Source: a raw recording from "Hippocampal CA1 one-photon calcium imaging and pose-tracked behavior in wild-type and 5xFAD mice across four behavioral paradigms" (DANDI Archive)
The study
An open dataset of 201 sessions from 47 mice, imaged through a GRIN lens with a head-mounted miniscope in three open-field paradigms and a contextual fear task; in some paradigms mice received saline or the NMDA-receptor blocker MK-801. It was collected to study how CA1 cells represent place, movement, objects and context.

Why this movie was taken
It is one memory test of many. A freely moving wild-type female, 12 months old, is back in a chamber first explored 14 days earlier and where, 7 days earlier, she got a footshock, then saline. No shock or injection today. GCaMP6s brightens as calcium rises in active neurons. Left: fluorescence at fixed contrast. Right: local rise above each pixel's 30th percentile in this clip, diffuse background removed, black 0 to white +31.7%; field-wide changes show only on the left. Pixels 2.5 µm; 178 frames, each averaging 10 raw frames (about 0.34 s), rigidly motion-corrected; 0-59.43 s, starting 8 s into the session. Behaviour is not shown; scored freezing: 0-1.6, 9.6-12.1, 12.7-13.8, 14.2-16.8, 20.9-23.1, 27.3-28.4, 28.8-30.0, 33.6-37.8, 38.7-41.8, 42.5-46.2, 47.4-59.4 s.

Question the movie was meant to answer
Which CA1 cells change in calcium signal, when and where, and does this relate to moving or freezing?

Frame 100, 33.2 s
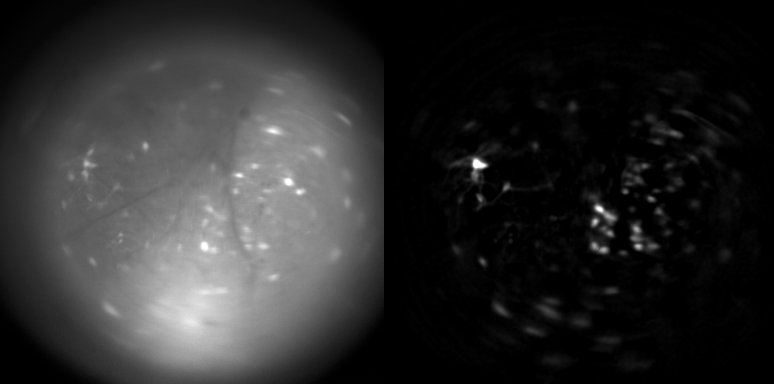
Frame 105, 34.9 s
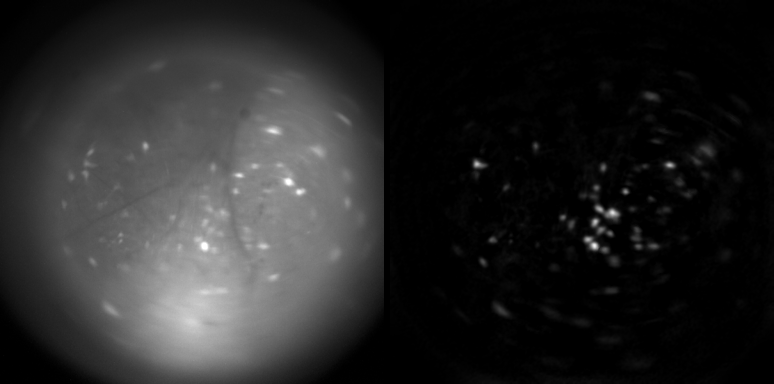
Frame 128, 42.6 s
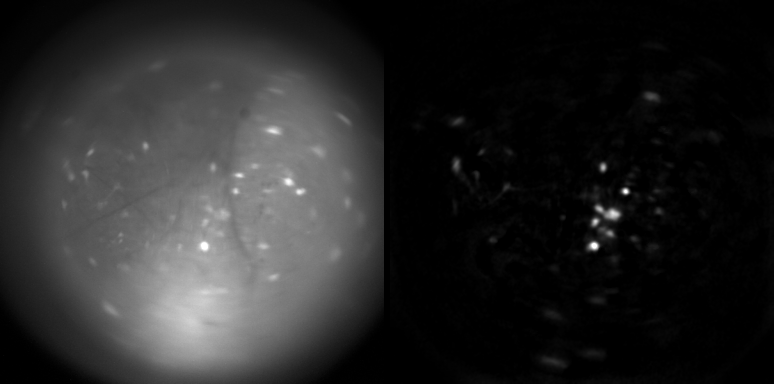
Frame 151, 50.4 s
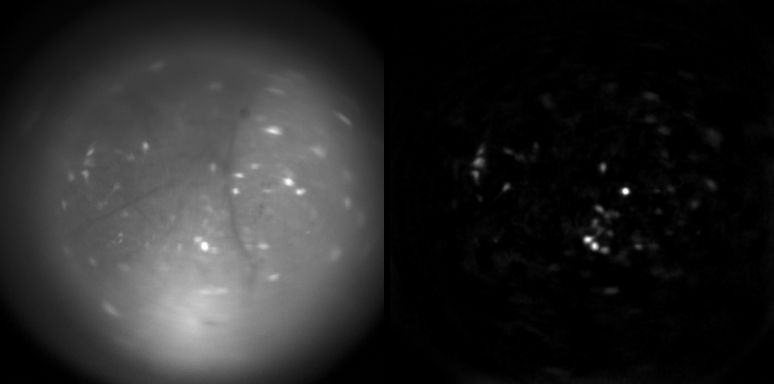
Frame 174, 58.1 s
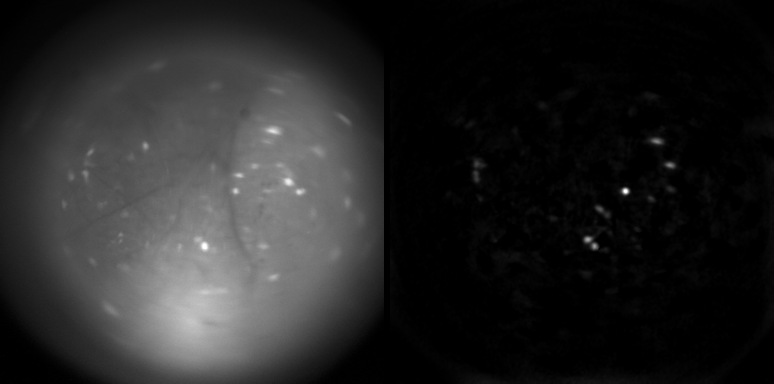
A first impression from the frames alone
One cell switches into a lit state during the population burst near 33 s and stays there until the clip ends. Frames: a faint spot is present at 33.2-34.9 s, brighter at 35.6-37.3 s, then sharp and nearly constant to 59.4 s. It stays lit through field lows (40.6, 54.1 s) and highs, while neighbours rise and clear within seconds. Established: GCaMP6s clears a burst in about a second or more, so more than 20 s needs continued calcium entry, very slow extrusion or a non-neuronal source. Inference: a stepwise onset at a network burst, followed by a plateau independent of population state, resembles persistent firing (plateau-potential or cholinergic type) or an interneuron changing mode. An astrocyte or unhealthy cell is possible. The notes record the persistence but not its start at the burst.

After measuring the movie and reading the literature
One slow cell topped up by successive bursts
One hippocampal cell became about three times brighter halfway through a one-minute clip and stayed bright to the end, but it climbed in steps with all six later bursts of the imaged field and usually faded between them, so it looks more like a slow cell being topped up than one that switched on once.

What is untested comes first. Spikes, cell type, this cell's decay after a single isolated event and its eventual switch-off could not be measured, so any mechanism is inference. Model fits did not decide between slow decay and sustained firing: a leaky integrator barely beat a sigmoid, shifted drives did nearly as well, and a whole-clip fit ran to the edge of its time-constant grid.

The first reader saw one cell by a vessel switch on in the burst near 33 s and stay lit regardless of its neighbours. The persistence is real: in the left panel it averages 17.5 grey levels before 28 s and 52.4 after 38 s. Its width is stable and static neighbours do not brighten with it. It was faintly visible from the start.

The switch is a staircase, with its largest step at 36-38 s, in the burst after the one at 33 s. The plateau is uneven: the cell rose in 6 of 6 field bursts after 30 s and fell in 4 of 5 later field falls. The exception counts for the first reader: during the largest later field fall, 33.6-36.3 s, the cell did not fall. Frame-to-frame changes follow the field with r=0.78, but 23 of 104 spots do so above 0.5, so burst locking is shared. What sets this cell apart in the movie is how much it retains between bursts, a median of 82% against 44%. It alone passed the quiet-then-held test here, whereas 10 cells passed in four of five other movies, none burst-locked; the four other mice's movies had no spots locked above 0.5, so they are a weak test of the combination.

The likeliest biology, about 60%, is a neuron with slow apparent calcium decay topped up by successive bursts. Its recruitment is a separate fact. Five of five earlier bursts changed it by no more than 4.9 levels, and its slope on 23 partner spots rose from 0.04 to 1.53 although they were already active early, less strongly. A changed ensemble therefore does not fully explain it. It coincides loosely with long freezing, but one transition is no test.

Could the processing have made this? Averaging ten raw frames (0.34 s) and rigid correction cannot create a threefold, spot-confined rise over seconds; the right panel's percentile baseline does not affect the left-panel trace. One-photon overlap of another cell remains possible, and the 59 s excerpt hides the ending.

The nearest paper opened describes drug-induced persistent firing in CA1 slices; slow signals from long GCaMP expression are known. No source paper was found. New is only this single case.

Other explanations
1) Sustained or persistent firing with bursts on top, about 20%. For: deepest late trough is 43.5 against 17.5 before; no fall at 33.6-36.3 s; uneven decay. Against: staircase, falls in 4 of 5 later field falls; no spike data.
2) Interneuron or immobility-active cell changing mode, about 10%. For: the rise precedes and enters long freezing (33.6 s on). Against: not raised in earlier freezing bouts (9.6-16.8, 20.9-23.1 s); one transition only; type untested.
3) Astrocyte or unhealthy/nucleus-filled cell alone, about 8%. For: bright at rest, CAG promoter not neuron-specific, old animal, slow decay. Against: rises of about 2 s in register with 23 burst-locked partner spots; a matching spot still fluctuates a month later. Nuclear filling as the cause of slow decay is not excluded.
4) Focus drift, haze or display artefact, about 2%: width and neighbour controls, 1 of 600 random places, same in left panel. Out-of-plane overlap of a second cell cannot be excluded in one-photon data.

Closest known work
Nearest opened: PMC10062487 (passages read), persistent firing of CA1 pyramidal cells under cholinergic agonist in rat slices. Same: CA1 activity outlasting a trigger. Differs: patch clamp, drug, current pulse; our cell is re-raised by each burst and usually falls between. Left as new: one in vivo cell, one minute, slow accumulation over six bursts after a change in participation.
PMC6608968 (passages read): CA1 activity correlated with freezing in trace fear; population and cued, no sawtooth cell in passages read.
PMC6428725 (passages read): CA1 interneuron calcium in locomotion and immobility; identified cells, head-fixed, dendrites.
PMC9699699 (passages read): long GCaMP expression, nuclear filling, distorted slow calcium activity; cortex and culture. Same possible cause of slow decay, which cannot be seen here.
PMC7359370 and PMC11265795: abstracts only, not opened; correlated ventral CA1 ensembles at fear retrieval, and aberrant calcium microwaves after viral indicators.

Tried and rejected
Focus drift and haze leakage: rejected. One-off switch at 33 s: rejected, largest step at 36-38 s. Full independence from population: rejected (6 of 6 bursts, r=0.78), though one large field fall was not followed. Leaky-integrator fits as proof: not decisive. Burst locking as a special feature: rejected, 23 of 104 spots have it. Ensemble switch as full account of recruitment: rejected, partners were active early without moving this cell (r=0.03, slope 0.04). Gaussian amplitudes at 2.5-4 s are failed fits and unused. Run-above-half survey did not single the cell out (rank 5 of 104), since fading cells score too; replaced by a check.

